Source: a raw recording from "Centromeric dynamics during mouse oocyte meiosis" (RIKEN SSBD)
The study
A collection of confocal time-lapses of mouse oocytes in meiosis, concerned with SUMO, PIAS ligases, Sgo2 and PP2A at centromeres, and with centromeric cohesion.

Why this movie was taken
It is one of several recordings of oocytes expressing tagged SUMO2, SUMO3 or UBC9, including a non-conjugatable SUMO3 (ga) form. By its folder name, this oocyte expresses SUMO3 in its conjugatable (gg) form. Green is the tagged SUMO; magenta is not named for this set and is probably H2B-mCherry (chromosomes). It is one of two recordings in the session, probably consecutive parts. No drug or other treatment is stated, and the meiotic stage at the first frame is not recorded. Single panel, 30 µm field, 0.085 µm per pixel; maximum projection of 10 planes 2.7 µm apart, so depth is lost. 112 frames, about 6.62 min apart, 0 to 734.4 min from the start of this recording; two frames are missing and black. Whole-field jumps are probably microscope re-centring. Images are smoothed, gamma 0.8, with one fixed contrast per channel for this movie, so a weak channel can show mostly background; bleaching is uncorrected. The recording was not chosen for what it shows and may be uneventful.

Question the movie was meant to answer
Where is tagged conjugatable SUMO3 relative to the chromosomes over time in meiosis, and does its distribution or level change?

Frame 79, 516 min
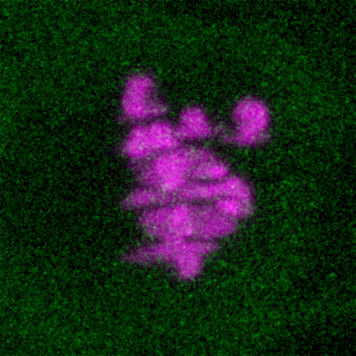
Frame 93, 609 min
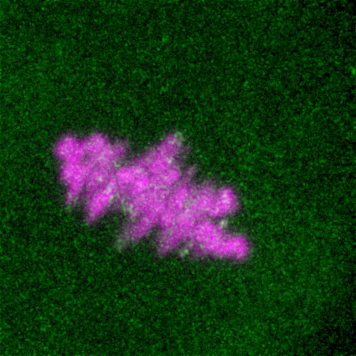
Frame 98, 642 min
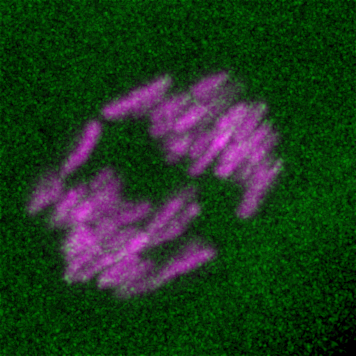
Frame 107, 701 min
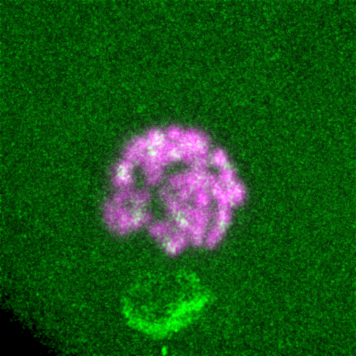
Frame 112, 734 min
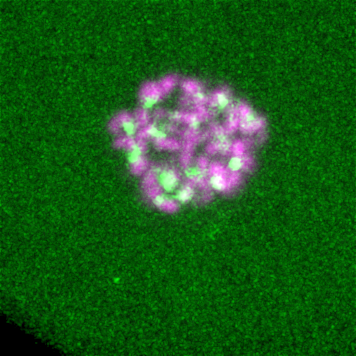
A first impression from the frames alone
Chromosomal SUMO3 surges about 70-90 min after anaphase onset. Frames: the small spots of 701-708 min give way to about a dozen very bright foci by 734 min. Earlier notes found no matching rise in H2B or in cytoplasmic SUMO3, so shallower depth alone is unlikely. Inference: SUMO3 is recruited or conjugated locally as the oocyte probably passes into prometaphase II, after a smaller step at 648-668 min. This could accompany remodelling of pericentromeres for meiosis II, a fall in deSUMOylation, or formation of SUMO bodies. The recording ends while the signal is high, so its peak is unknown.

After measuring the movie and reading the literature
SUMO spots flare briefly between meiotic divisions
In one egg, spots of the small tag protein SUMO3 on the chromosomes brightened about 65 to 95 minutes after the first division began, and in a second egg, carrying the sister protein SUMO2, similar spots brightened and then vanished as the chromosomes spread out for the second division.

What could not be shown comes first. There is no centromere marker, no non-conjugatable SUMO3 movie after anaphase, and my test of whether the spots lie near dyad ends failed: in 8-10 elongated objects per frame they were no nearer the ends than chance. Cause, conjugation and centromeric position are therefore inferred.

The brightening itself is seen. In the main SUMO3 oocyte, spots on the followed chromosomes hold a modest level from about 25 to 60 minutes after separation, after a short early bump. From frame 108 they brighten: contrast of the twelve strongest rises from 63 to 103, and summed focal signal about triples, with saturation hiding some of the gain. H2B contrast and cytoplasmic SUMO3 stay flat, so depth or projection is an unlikely cause, though only a projection is available. Two corrections to the first reader: the change is mainly focal, with a flat median, and the number of spots shows no clear increase.

The recording stops while the signal is high. The SUMO2 oocyte supplies a probable ending: spots grow over the same interval, stay high at 86-106 minutes, and are down to near-background contrast by about 140-150 minutes, as the dyads leave the ball and spread. Cytoplasmic SUMO2 does not fall meanwhile. Its early rise is partly optical, because cytoplasm brightens too. Summed signal rises in both oocytes, so redistribution alone does not explain the gain. In both, the rise begins while the chromosomes are still a compact ball, earlier than the prometaphase II that the first reader proposed.

The count is small. Of three SUMO3 sets followed after anaphase, one shows the late rise; one ends at 66 minutes with only moderate spots; the third loses its spots, but lies in the smaller lobe and is probably the polar body. The full rise and fall is in one SUMO2 oocyte.

The best explanation is a transient focal enrichment of SUMO2/3 between the divisions, probably pericentromeric. That location rests on the study's subject. PMC12436617, which I opened in part, cites Ding and colleagues (2018), whose title names a post-anaphase SUMO pathway maintaining centromeric cohesion, and says SUMO and PIAS are needed for pericentromeric cohesin after anaphase I. I could not open Ding's paper; that it describes SUMO2/3 near centromeres in late anaphase and telophase I is unverified recollection. At most, the timing of the late rise and of its clearance is left as new, and the paper may already show both.

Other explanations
1. Depth, focus or maximum projection, about 5%. For: the set rotates and is re-centred; planes are 2.7 µm apart; overlap can stack signal; in SUMO2, cytoplasm rises from 13 to 40 over frames 87-96, so its early rise is partly optical. Against: over frames 107-112 of the main movie H2B and cytoplasm are flat while foci rise; the SUMO2 loss occurs with cytoplasm at or above its earlier level.
2. Pure redistribution or compaction of a fixed chromosomal pool, about 7%. For: in SUMO2 the median falls from 50 to 19 over frames 90-99 while foci rise. Against: the summed signal rises in both oocytes (366 to 671; 637 to 895), with the non-focal part about steady in SUMO2 (462 to 431 by frame 97).
3. SUMO bodies or another chromosomal site rather than pericentromeres, about 30%. For: the end-position test failed. Against: foci ride on individual dyads, and the source study is about centromeric SUMO.
4. Non-covalent recruitment rather than conjugation, about 15%; overlaps with the main explanation; untested.
5. General fall in deSUMOylation, about 10%. Against: cytoplasm and median chromosomal signal flat at frames 107-112 in the main movie.

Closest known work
Nearest opened: PMC12436617 (passages). Same: the SUMO pathway and PIAS are required for pericentromeric cohesin after anaphase I in oocytes, targets unknown, citing Ding et al. Differs: no SUMO time course in the passages read. Left as new relative to it: only the timing of the focal rise (2 oocytes) and of its loss (1 oocyte).
Ding et al. 2018 (no PMC id, not opened): same stage and subject, probably these movies; may well show the timing.
PMC8206635 (review, passages opened): SUMO2 and SUMO3 at the centromeric region at MI and MII, citing Feitosa 2018. Differs: no wave between divisions in the passages read; here SUMO2 foci are largely lost on spread second-division chromosomes.
PMC11496499 (passages opened): SUMO2/3 with Aurora B at pre-MI, MI and MII, but not at the anaphase midzone; stages, not a live time course.
PMC8629431 and PMC8013787 (passages opened): centromeric cohesin protection and deprotection; no SUMO result in the passages returned.
PMC6679583 (abstract only): SUMO in C. elegans oocyte anaphase; different organism and site.

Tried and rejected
Foci near dyad ends: tested and not supported; withdrawn. Depth, focus or bleaching as the cause: unlikely on H2B and cytoplasm controls. Pure redistribution: summed signal rises. More foci over time: not supported by counts. A rise of the whole chromosomal signal: median flat, though the sum outside foci rises from 248 to 312. The ga comparison: the one ga movie offered ends before anaphase. Polar-body comparison in L12: foci contrast 60 at frame 104 to 31 at frame 112, focal sum 94 to 17; the set is in the smaller lobe, but its identity is inferred. L17 has lagging chromosomes or a bridge, so it may not be a clean normal division.

